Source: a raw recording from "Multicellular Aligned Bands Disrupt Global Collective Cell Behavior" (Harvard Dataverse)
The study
The authors confine primary pig aortic valve interstitial cells to circular collagen islands, nominally 400 µm across, microcontact-printed on soft (~20 kPa) polyacrylamide gels, and examine how the cells organise collectively. The cell type of this file is inferred from the paper.

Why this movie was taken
It is one of several islands imaged daily with calcium depleted from 24 or 48 h after seeding. EDTA binds calcium, which cadherin-based cell-cell junctions need. Here 1 mM EDTA was present from 24 h to the end, its addition inferred to come just after frame 1; dose and group come from the paper and slides. Grey is 20x phase contrast, with no fluorescent marker; 0.70 µm per pixel, field 694 µm. The four frames, at one stage position, are culture days 1, 2, 3 and 4 (0, 23.9, 47.1 and 70.8 h; day 1 is about 24 h after seeding). Single cells cannot be followed between frames. Focus, optical contrast and position vary between visits, and frames are not registered, so shifts or contrast changes may not be biological. Images were binned 2x2, background-flattened and shown at one fixed contrast. This file includes no untreated island for comparison.

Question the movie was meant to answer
Does depleting calcium from 24 h affect the arrangement, shape or number of cells on the island over the following days, and if so how?

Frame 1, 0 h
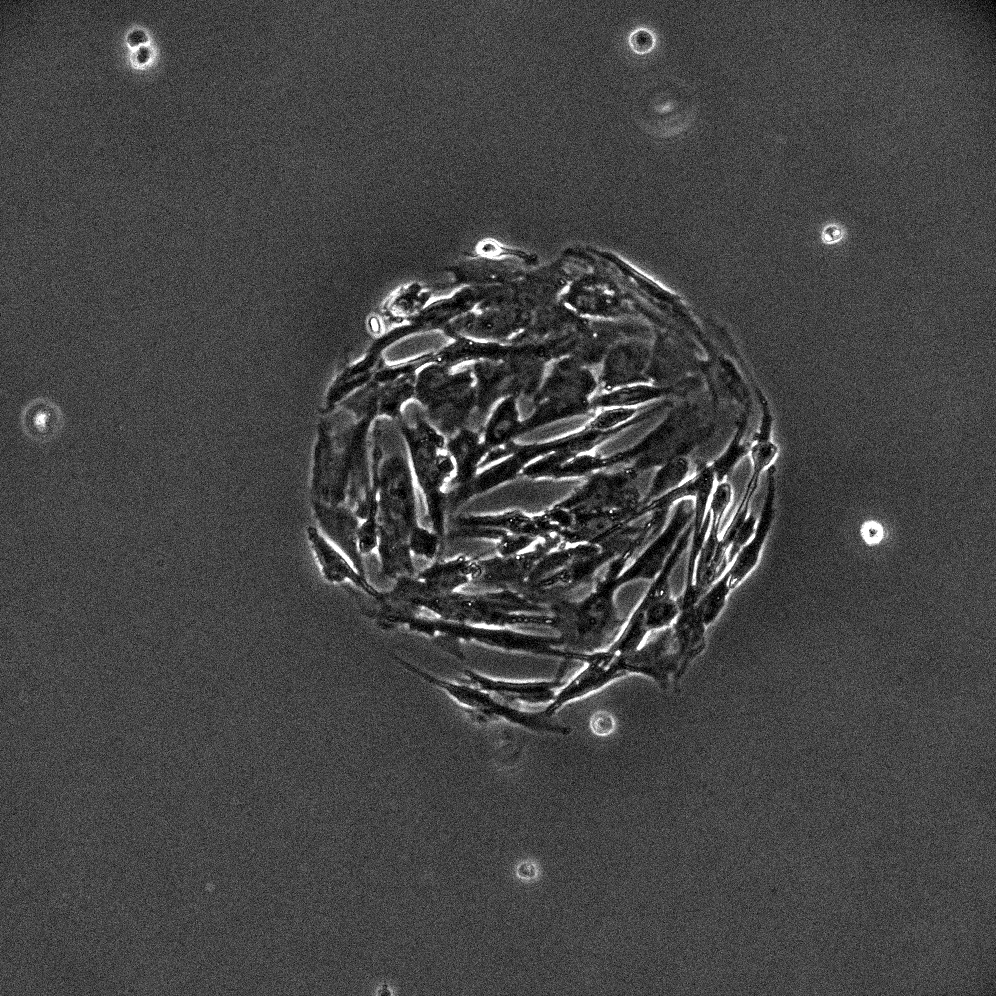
Valve interstitial cells are the fibroblast-like cells that maintain aortic valve matrix. Here they adhere through integrins to a collagen island, while the bare gel around it offers them little to grip. They pull on this soft substrate with actomyosin, and edge guidance and crowding can align them even with few junctions: on other circular islands, 3T3 fibroblasts without clear cell-cell junctions still follow the rim. Cadherin tension adds a collective pull; in a strongly junctional rat fibroblast line on stiff islands it turns rim cells to point inward, and chelating calcium with EGTA keeps them along the edge instead (PMC8478414). EDTA will test that junctional part by removing calcium that cadherins need. It is not a clean test, because integrins also depend on divalent cations and calcium signalling supports contraction and survival.

In this baseline, presumably just before EDTA, the cells have attached, spread and filled most of an island about 330 µm across, but not yet a closed layer: lens-shaped gaps of bare substrate remain between them. Cells at the margin are slender and mostly follow the boundary, as expected if they cannot spread past the collagen. Inside, order is partial: spindle cells through the centre and right already share a slanting axis, while groups at the left and lower right point elsewhere and broader, flatter cells occupy the upper part. Many cells touch, but phase contrast cannot show whether cadherin junctions join them. The few round cells off the island have not spread, consistent with collagen restricting adhesion; some may be dead or dying.

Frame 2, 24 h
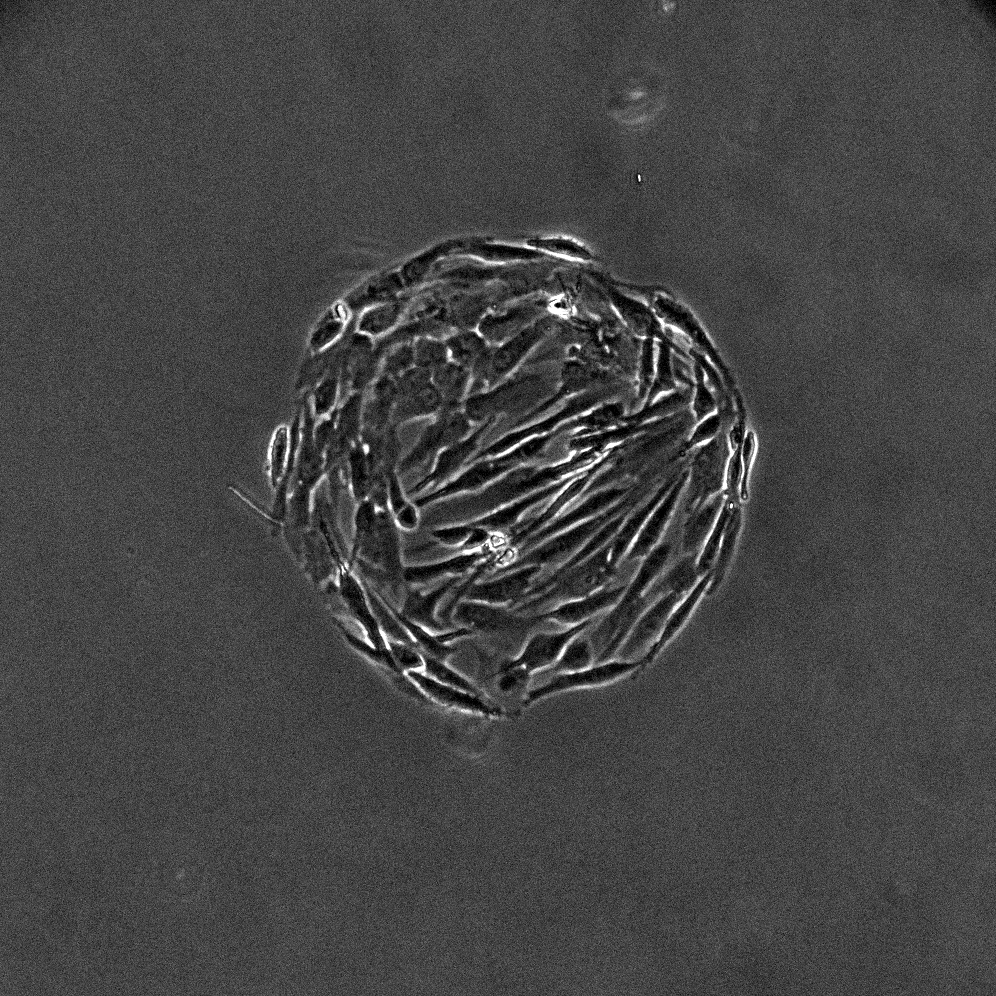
The cells stay attached under EDTA and keep organising, so this dose has neither stripped them from the collagen nor scattered them. They have closed most of the gaps between them, probably by spreading, rearranging and dividing; the cell bodies look more numerous, but no division is visible and I cannot count them reliably. Through the centre and lower right, the cells have built on the slanting axis already present at 0 h: long spindle cells now run along it in a broader, more uniform array that fans out from the right side. Margin cells follow the boundary more closely than before, while shorter, polygonal cells occupy the upper left, so alignment remains regional.

Crowding and edge guidance could produce this with weakened cadherin junctions; rim-following is what loosely joined fibroblasts do on circular islands, so it does not show that junctions are intact. Alternatively, junctions may persist: if the medium has the usual 1.8 mM calcium, 1 mM EDTA would leave a substantial fraction free. Two larger islands in this dataset, not yet given EDTA, also fill and gain order over this same culture day, so early calcium depletion causes no obvious arrest here, though modest slowing cannot be excluded. A few bright bodies with irregular outlines on the layer may be dying or detaching cells or debris; most loose cells outside are gone, probably washed away.

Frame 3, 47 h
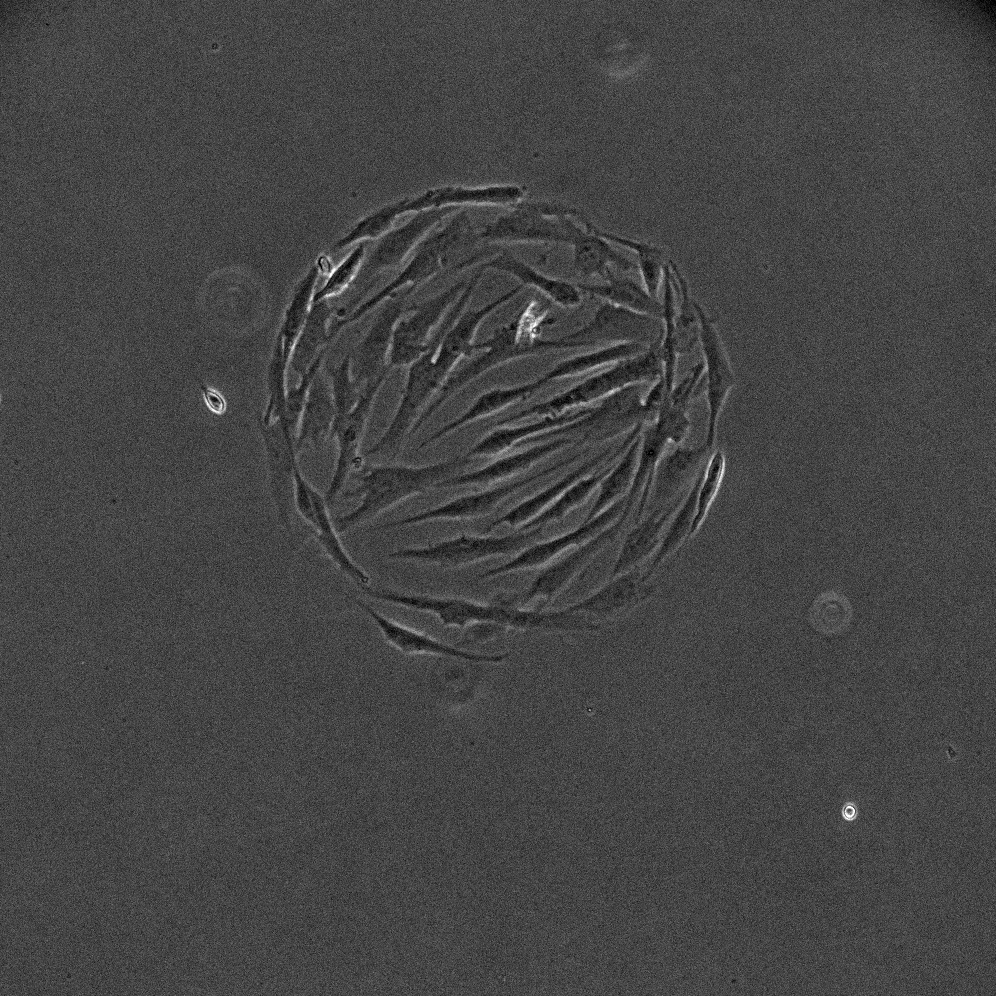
The layer looks looser, yet its interior is more uniformly aligned than at 24 h. The spindle cells still fan out from the right side along nearly the same axis, but wider spaces now separate many of them, and the gap closure seen at 24 h has not held; very roughly a quarter of the island now looks as blank as the gel outside. Fewer cell bodies stand out, about 50 by eye. The crowded polygonal patch at upper left has given way to sparser, elongated cells lying obliquely, so that this region now joins the fan, and this accounts for most of the gain in order. Margin cells still follow the boundary, though the lower rim is more broken.

Cells have probably been lost through death or detachment, with survivors elongating into the space; weakened cadherin contacts, reduced integrin grip or poorer survival could each contribute. Only a couple of rounded cells lie off the island, and their origin is unknown. Cells may also have flattened, but the weaker halos could be optical, and very thin cell sheets could fill some apparent gaps. Persistent order despite looser packing suggests that continuous tight contact is not needed to maintain alignment, though it does not show that the junctions are gone.

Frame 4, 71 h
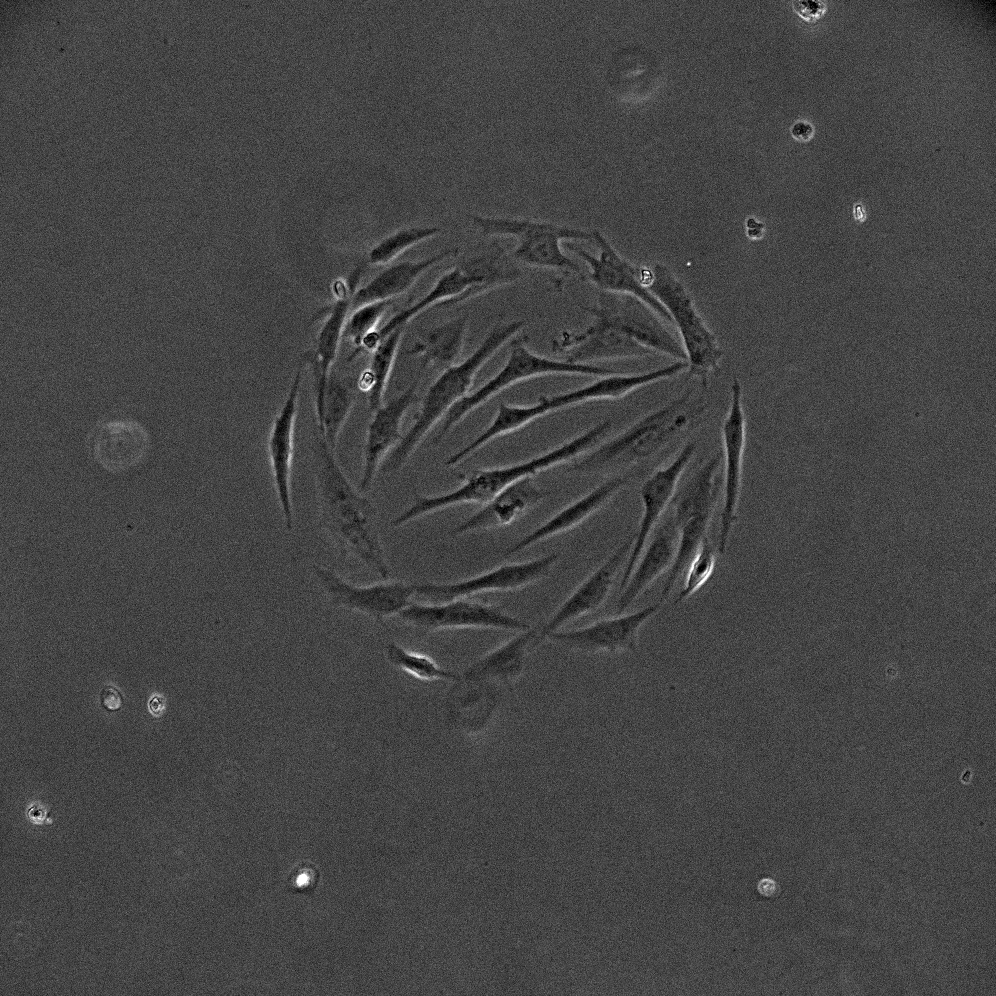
The island has probably lost cells faster than it replaced them: the layer has opened into separate spindle cells with broad bare gaps. About 35 to 40 cells can be picked out, against about 50 at 47 h, and the blank area has grown from very roughly a quarter to over a third of the island, which itself has not shrunk. Continuing loss makes it more likely that cells were already being lost at 47 h, rather than only flattening. One faint central cell has a dark, clumped body in or on it and others look granular or fragmented, so some are probably dying. More rounded cells and fragments lie off the island, though their origin is unknown.

The survivors remain spread, and several still touch at their tips; some converge at one point on the right, where concave edges suggest they still pull. The fan keeps its axis inside and most margin cells follow the boundary, so order outlasts dense packing. It may be inherited from the crowded layer, with edge guidance and remaining contacts helping to hold it.

Under EDTA, then, this island first filled and aligned, then thinned. Three sister islands given EDTA at 24 h also open up over this interval, so the loss is not peculiar to this one. Weakened cadherin contacts, poorer integrin grip or reduced survival could explain it; without an untreated island at this age, none can be assigned to calcium depletion.

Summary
Valve interstitial cells grip the collagen island through integrins and pull with actomyosin. The island edge, crowding and cell contacts can together turn this pulling into shared alignment. At 0 h, presumably just before EDTA, the cells had filled most of the island but left gaps; central and right-hand spindles already shared a slanting axis, while other groups did not. By 24 h the layer had nearly closed; long spindle cells formed a broad array along that axis, fanning from the right side, margin cells followed the boundary more closely, and polygonal cells packed the upper left. By 47 h the layer had loosened to about 50 distinguishable cells and the polygonal patch had given way to sparser, elongated cells that joined the fan. By 71 h I can distinguish only about 35 to 40 cells, mostly separate spindles, with bare gaps over roughly a third or more of the island, and one central cell bore a dark clump suggesting death. The island therefore filled and aligned, then lost cells, probably through death or detachment outpacing division, while the survivors kept their order.

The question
The movie answers this partly. It describes what happened under EDTA but cannot show that calcium depletion caused it. Arrangement: interior alignment rose from 0 to 47 h along an axis present before EDTA and held at 71 h, so this treatment did not abolish order. Shape: polygonal cells were prominent at 24 h, and separate, elongated spindles dominated by 71 h. Number: cells appeared denser at 24 h, then fewer at 47 and especially 71 h; the widening gaps support real loss, although weaker contrast at 47 h limits counting.

Other islands help. Two islands still without EDTA also filled and gained order from day 1 to day 2, so early ordering here looks unimpaired. Three sister islands treated at 24 h also thinned by day 4, whereas those two islands, given EDTA at 48 h, stayed packed on day 4. That makes decline with culture age alone less likely. But they too had by then spent about 47 h in EDTA, as this island had when it loosened, so exposure time alone does not set the loss. They are also larger and labelled as different samples, so this is no matched control. Without one, or junction staining, altered cadherin contacts, integrin grip and survival cannot be separated. The rim is weak evidence either way, since fibroblasts with few junctions also follow a circular edge (PMC8478414).

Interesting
1. The interior keeps its slanting axis within a few degrees from 0 to 71 h, before EDTA, through crowding and after thinning. Cells may retain an orientation set in the first day, perhaps through aligned matrix they deposited. I am confident of the persistence, but memory is a guess. Remove the cells, stain fibronectin and collagen, and reseed.

2. Interior spindles meet boundary-following cells at a steep angle on the right, with several tips converging at 71 h. This could be an orientation defect where tension concentrates. The mismatch is clear; the mechanics are uncertain. Traction force microscopy, laser cuts and repeated islands would test whether the site is stressed and recurrent.

3. The polygonal upper-left patch at 24 h becomes sparse, elongated, aligned cells by 47 h. Loss of neighbours may free cells to lengthen, or polygonal cells may be lost preferentially. The regional change is fairly certain, but its route is unknown. Time-lapse every 10 to 15 minutes with nuclear and death reporters, with and without EDTA, would distinguish these.

